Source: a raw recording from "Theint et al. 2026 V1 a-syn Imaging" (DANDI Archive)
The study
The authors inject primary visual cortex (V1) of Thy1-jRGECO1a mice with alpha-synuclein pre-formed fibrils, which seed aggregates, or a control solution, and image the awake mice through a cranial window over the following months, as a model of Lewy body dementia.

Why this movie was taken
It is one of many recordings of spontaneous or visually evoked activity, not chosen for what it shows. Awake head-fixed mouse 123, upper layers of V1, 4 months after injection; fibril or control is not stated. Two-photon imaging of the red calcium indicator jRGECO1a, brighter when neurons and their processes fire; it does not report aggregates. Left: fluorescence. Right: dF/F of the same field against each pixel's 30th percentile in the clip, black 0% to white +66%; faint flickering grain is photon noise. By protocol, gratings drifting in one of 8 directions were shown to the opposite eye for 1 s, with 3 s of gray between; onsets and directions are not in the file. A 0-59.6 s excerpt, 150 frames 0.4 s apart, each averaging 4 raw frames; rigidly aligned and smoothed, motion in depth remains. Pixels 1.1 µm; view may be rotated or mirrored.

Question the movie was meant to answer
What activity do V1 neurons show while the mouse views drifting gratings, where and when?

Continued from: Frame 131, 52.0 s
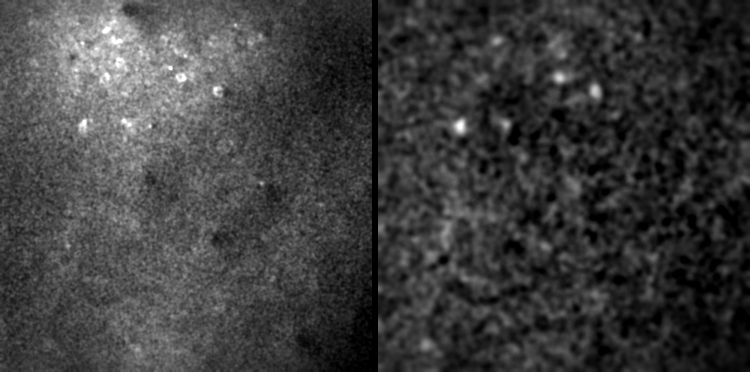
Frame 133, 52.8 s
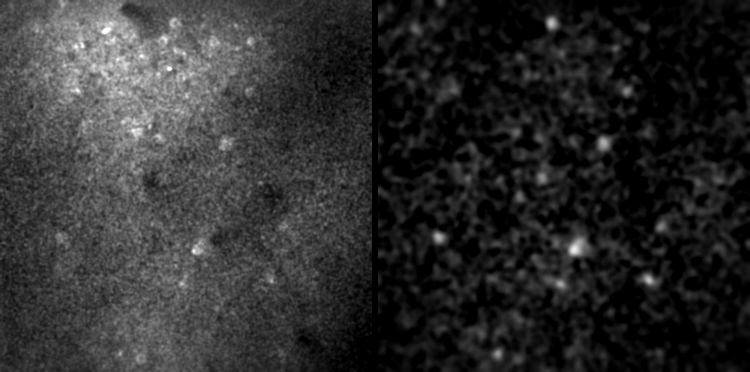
The upper group goes quiet, and activity passes to a scattered set of cells mostly lower in the field. By 52.4 s the four somata have almost vanished, leaving a faint trace of the left-hand cell. This is a brief response compared with its earlier bursts, and the speed fits clearance by this fast indicator once spiking stops.

A lower-left soma, not evident at 52.0 s, is bright at 52.4 s and still visible at 52.8 s. It persists while the neuropil sinks, so it really fired.

At 52.8 s a neuron beside the central vascular gap is strongest, at the site that fired at 23.2 s, with smaller ones below it and at lower right. The smaller ones glowed faintly at 52.4 s, so calcium may be accumulating over successive spikes. Ring-shaped somata elsewhere stay in place with little change, which makes a depth shift an unlikely common cause. Shared input could link these cells, but one event does not show whether it came from a grating.

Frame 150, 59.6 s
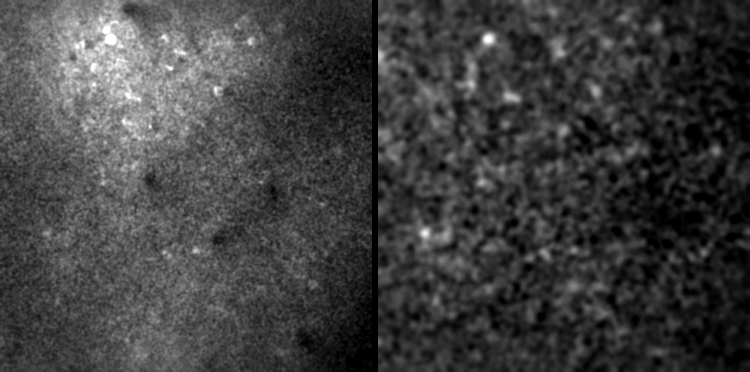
Firing stays sparse to the end of the excerpt, and the left-hand neuron gives its strongest burst. After 52.8 s a cell at the lower border fires briefly; at 54.0 and 55.2 s nearly the whole field is at or below baseline, with only a faint lower-right cell each time, not the same one. The left-hand cell is then very bright from 55.6 to 56.4 s and still visible at 56.8 s, while another cell low in the field peaks at 56.0 s. The onset comes 3.6 s after its 52.0 s response, 16 s after the burst at 39.6 s and 32 s after that at 23.6 s. Thirty-two seconds is the time needed to show all 8 directions once, so recurrence of a preferred grating is the simplest explanation.

Neuropil signal sinks in steps from 56.0 s to its lowest level at 57.2 s, when even the left-hand cell has gone, then rebounds by about a quarter at 57.6 s. Vessels and fixed structures stay in place, so a shared lull and return of input is likelier than lost focus. At 58.4–58.8 s several somata fire, including the ones on the right and beside the central vascular gap seen earlier. By 59.6 s an upper cell, already bright at 58.8 s, and a lower-left cell stand out as neuropil rises.

Individual neurons thus fire briefly at scattered sites, sometimes in clusters. Their pattern tends to recur at multiples of 4 s, most strongly after 32 s, so gratings probably drive part of it.

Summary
In upper V1, pyramidal neurons receive visual and local input. Spikes admit calcium, which brightens jRGECO1a until the calcium is cleared, while inhibition helps keep firing sparse. Here small, changing sets of neurons fired in brief bursts. One left-hand cell, at the edge of the brightly labelled region, was active at the start and began bursts at 3.6, 7.2, 20.0, 23.6, 35.6, 39.6, 52.0 and 55.6 s, sometimes joined by the cell below it (7.2–8.0, 20.0 and 39.2–40.0 s). Other cells took turns: a loose cluster at 12.4–12.8 s in which one cell outlasted the others, staggered firing at 17.6–18.8 s, a lower-right cell at 29.2–31.2 s, two neighbours beside the upper vessel at 31.6–32.0 s, upper cells at 34.0 and 42.4 s, and several cells at 58.4–58.8 s. Neuropil signal rose and fell broadly, for example dropping by 10–16% within 0.4 s at 8.4, 16.4 and 22.0 s and sinking over 1.2 s to its minimum at 57.2 s. Vessels and labelled structures hardly changed across these falls, and fixed puncta dimmed much less than the diffuse signal. A shared loss of neuropil calcium therefore explains them better than loss of focus, though small depth shifts cannot be excluded.

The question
The movie answers most of where and when, and indirectly whether gratings matter. Scattered somata fire briefly, most conspicuously in the brightly labelled region but also at left, lower right and near the vessels; the apparent concentration may reflect better labelling. Grating onsets are not recorded, but activity carries the stimulus timing. The left-hand cell's onsets keep a nearly constant phase of the 4 s cycle and come in sets of two about 16 s apart. With it and the cell below left out, the pattern over 74 other sites still resembles itself more at multiples of 4 s than between them, most strongly after 32 s, the time for 8 gratings. Five recordings made during gratings, this one included, show the 4 s pattern; the one available black-screen recording, from another mouse, does not. Gratings therefore probably drive part of the firing. Different cells keep different phases, and several events fit no simple cycle, so spontaneous firing, offset responses or varied delays also contribute. Which direction each cell prefers cannot be read, and no effect of fibrils can be inferred.

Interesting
1. The left-hand cell answers in sets of two gratings, repeating about every 16 s. If directions were shown in a fixed order, opposite directions would fall 16 s apart, so this would be an orientation-selective neuron with little direction preference. I am confident of the timing, less of the tuning, because the order is unknown. The stimulus log and the rest of the session would test it.

2. Diffuse signal across the field drops and returns within fractions of a second while fixed structures stay put. In other mouse V1 work neuropil is visually driven and coherent over at least 200 µm (PMC5519560), and Thy1-jRGECO1a signals halve in 110–180 ms under anaesthesia (PMC6181368). Shared input or arousal could cause the swings. Confidence is moderate; pupil and running records and a calcium-insensitive label would separate calcium from movement or light changes.

3. Many bright puncta show little dF/F. In other jRGECO1a work such puncta co-localise with a lysosomal marker and respond weakly (PMC4846379), so indicator in lysosomes is the likely identity, with lipofuscin possible. Whether fibrils alter their number is open; lysosomal staining and comparison of control- and fibril-injected mice would help, since jRGECO1a alone cannot identify aggregates.

